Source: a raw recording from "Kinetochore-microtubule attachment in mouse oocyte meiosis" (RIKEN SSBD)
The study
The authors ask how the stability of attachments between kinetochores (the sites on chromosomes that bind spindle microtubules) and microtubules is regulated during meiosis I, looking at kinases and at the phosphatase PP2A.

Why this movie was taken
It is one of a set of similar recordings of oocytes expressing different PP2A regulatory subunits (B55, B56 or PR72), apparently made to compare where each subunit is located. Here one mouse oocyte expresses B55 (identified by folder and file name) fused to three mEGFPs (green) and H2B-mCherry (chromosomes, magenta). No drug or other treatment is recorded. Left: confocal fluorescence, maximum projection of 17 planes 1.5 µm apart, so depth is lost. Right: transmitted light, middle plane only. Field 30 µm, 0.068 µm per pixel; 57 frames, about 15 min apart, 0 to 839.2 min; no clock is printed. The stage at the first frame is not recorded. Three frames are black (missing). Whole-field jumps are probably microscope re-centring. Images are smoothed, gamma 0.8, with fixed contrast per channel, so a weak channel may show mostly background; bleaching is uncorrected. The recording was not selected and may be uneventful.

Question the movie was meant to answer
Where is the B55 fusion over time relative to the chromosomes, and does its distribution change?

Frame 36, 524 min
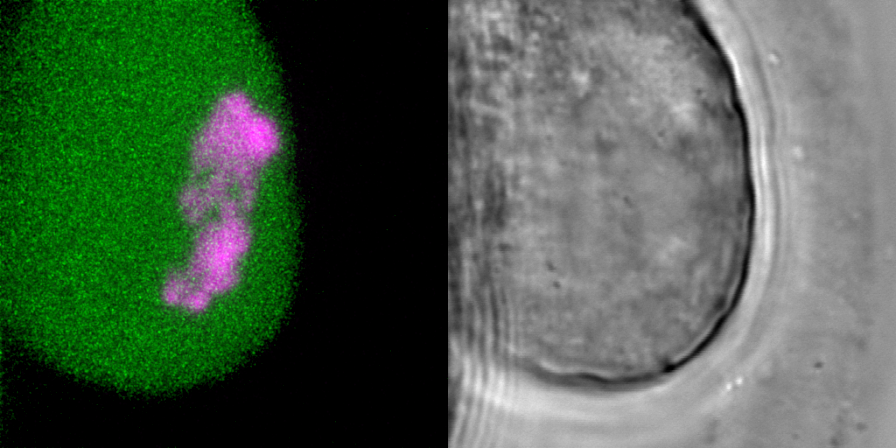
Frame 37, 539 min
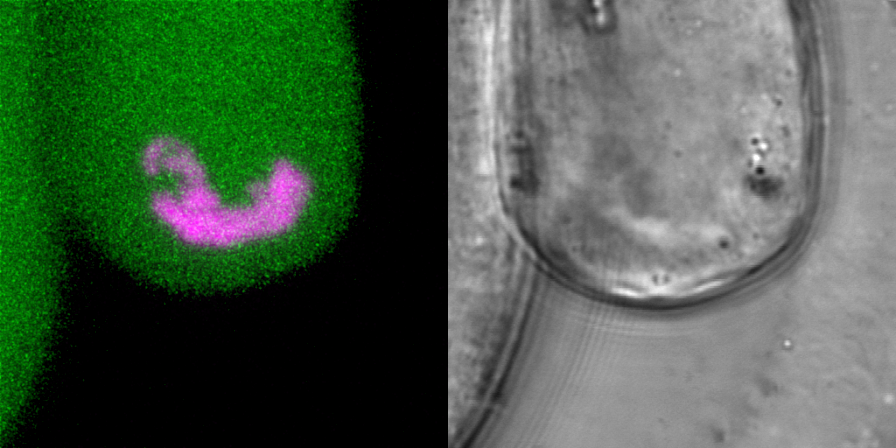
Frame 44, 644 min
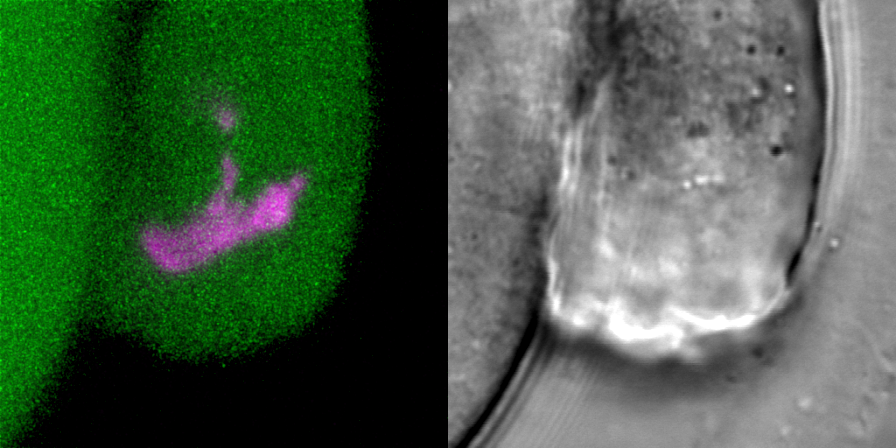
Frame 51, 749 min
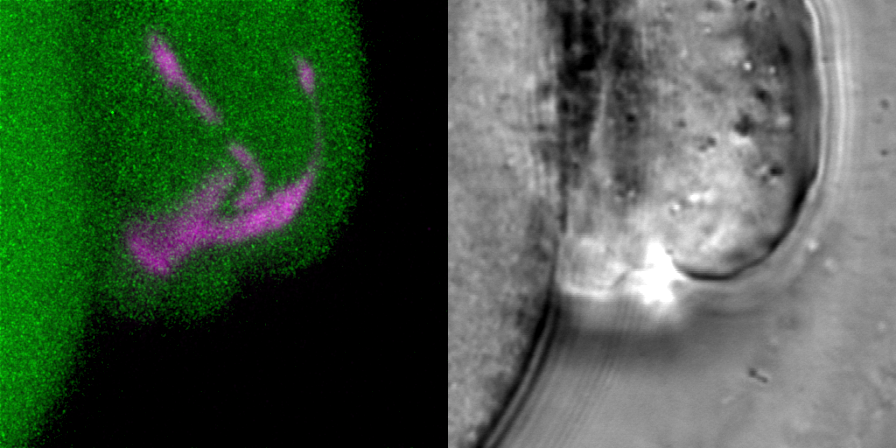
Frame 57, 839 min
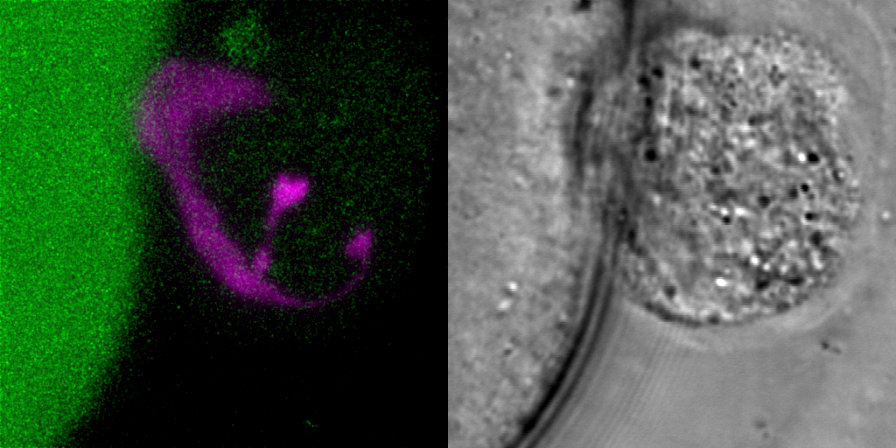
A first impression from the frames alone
Two bead-tipped chromatin strands extend in the same polar body and then behave differently, as if pulled independently. The frames show an arm leaving the bar's outer end from about 674 min. It thins by 734 min to a thread with a bead at its tip, and it is still about 8-9 µm long at 779 min, following the membrane a few µm inside it. A second strand (stalk plus rod) is longest around 734-749 min, then shortens and gathers into a bead by 779 min while the first stays extended. A slit in the bar opens into a loop over the same period. Rigid rotation of one folded sheet would have difficulty lengthening or holding one strand while shortening the other, although depth is lost in the projection. Inference: the dense leading ends could be centromeres pulled by surviving microtubules, as in an attempted second division of polar-body chromosomes, or chromatin carried by cortical actin flow. Known biology: mouse first polar bodies usually degenerate, and some divide. The notes describe the strands but not this opposite behaviour.

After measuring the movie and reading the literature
Chromatin threads stretch inside a dying polar body
In one mouse oocyte, a strand of fused DNA in the small discarded cell was drawn out to roughly 10 µm in projection and stayed long while a second strand shrank towards a bead, shortly before that small cell became leaky; what moved them is unknown.

What is missing comes first. No marker for microtubules, actin or centromeres was imaged and no z-stack is available, so the cause of the movement is untested. The description rests on 1 of 1 polar body; 0 of 5 other movies show it, and only 1 of those 5 could have done so over hours.

A mouse oocyte discards half its homologous chromosomes into a first polar body, which usually degenerates (established; also PMC3179692). Here the microscope followed that discarded set. After anaphase it fused into a smooth bent plate. A stalk with a rod grew from it by about 554-569 min, and from about 674 min a second arm left its outer end.

The observation holds. The arm's thin part grew from 3.1 µm at 674 min to 9.6 µm at 734, as a thread with a bead near its tip, then stayed long: 9.9 µm at 749 and 11.5 at 794. This last gain may partly be tapering of its base, so I claim only that it did not shorten. The stalk plus rod, from one landmark, stayed at 12.4-12.7 µm until 764 min, then fell to 10.9, 9.0 and 7.8 µm while its bead brightened. The drop by 779 min, the time first noted, is only about 1.5 µm.

Could the projection create this? Granules in the middle plane turned by under 1° per interval through 779 min, and the method recovers imposed turns. The outer tip passed them by up to 3 µm per 15 min. Whole-body rotation is therefore a poor account of the extension. Several results limit this. The direct comparison of 674 with 779 min fits less well (2.2°, residual 0.67 µm), so the body deforms slowly. The last step before leakage is not rigid. The rod's total intensity falls as it shortens, so tilt may contribute. Flow at other depths is not excluded.

The polar body was degenerating: its membrane wrinkled from about 590 min, and between 794 and 809 min it lost soluble GFP while the oocyte kept its own. The thread then shortened only about 10% in 30 min, which speaks against large elastic tension at that time.

My best account, as inference, is local force on deformable chromatin drawing out the arm, with release or compaction of the rod. After 734 min the outer tip barely advanced, so independent pulling during the opposite behaviour is not shown. An attempted second division lacks individual chromosomes and a bipolar figure. In the one informative other movie the chromosomes scatter as separate bodies.

The abstract does not concern this; the paper was not available. Searches of titles and abstracts found no such report.

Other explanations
(a) Rigid rotation of one folded sheet as the main cause (10%): against, granule fits through frame 53 with a working positive control. For, slit opening, flicker at the stack edge, falling strand intensity. Local tilt of the rod may contribute to its shortening.
(b) Flow or slow deformation of the polar body (15%): steps in the middle plane are rigid to about 0.1 µm, but the direct fit 46-53 leaves 0.67 µm and 2.5% scale; too small for about 8 µm of tip travel there, not excluded at other depths.
(c) Passive behaviour of dying chromatin alone (25%): explains a strand retracting into a brightening bead; does not easily explain the outer tip's advance.
(d) Attempted second division with centromere-led pulling (within the best explanation, about 10%): for, dense ends and speeds of 0.1-0.2 µm/min; against, no individual chromosomes, no bipolar figure, both strands in roughly one direction, a tail ahead of one bead.
(e) Cortical actin: the arm lies 2.6-5.6 µm inside the projected outline; 3D distance unknown; untested.
(f) Artefact of display, bleaching or splice (about 3%): total H2B constant, changes continuous. Phototoxicity or overexpression may have caused the degeneration; untested.

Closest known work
Nearest opened: PMC3179692 (passages only). Same: mouse polar bodies, said to be destined for degeneration, and cytoskeletal force in their extrusion. Left as new: the change of shape of chromatin inside a first polar body before it becomes leaky; the passages read do not mention it.
Not opened, search extracts only: PMC4963123 (RGS2 and tubulin in mouse polar bodies, so microtubules can be present); PMC4597206 (stretched chromosomes, not polar bodies); PMC7363986 (restates attachment instability in meiosis I).
Established knowledge, not tested: mouse first polar bodies usually degenerate and some divide.

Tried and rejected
Bleaching or loss of H2B (total constant). Whole-body rotation and middle-plane streaming as main cause (with positive control and the limits stated). A first granule tracker gave false matches and was replaced. The whole-trace rod length was replaced by a one-landmark length; the outer arm was not re-measured from a fixed landmark, so its late gain is not claimed. Early rod lengths and outline distances after frame 54 discarded.

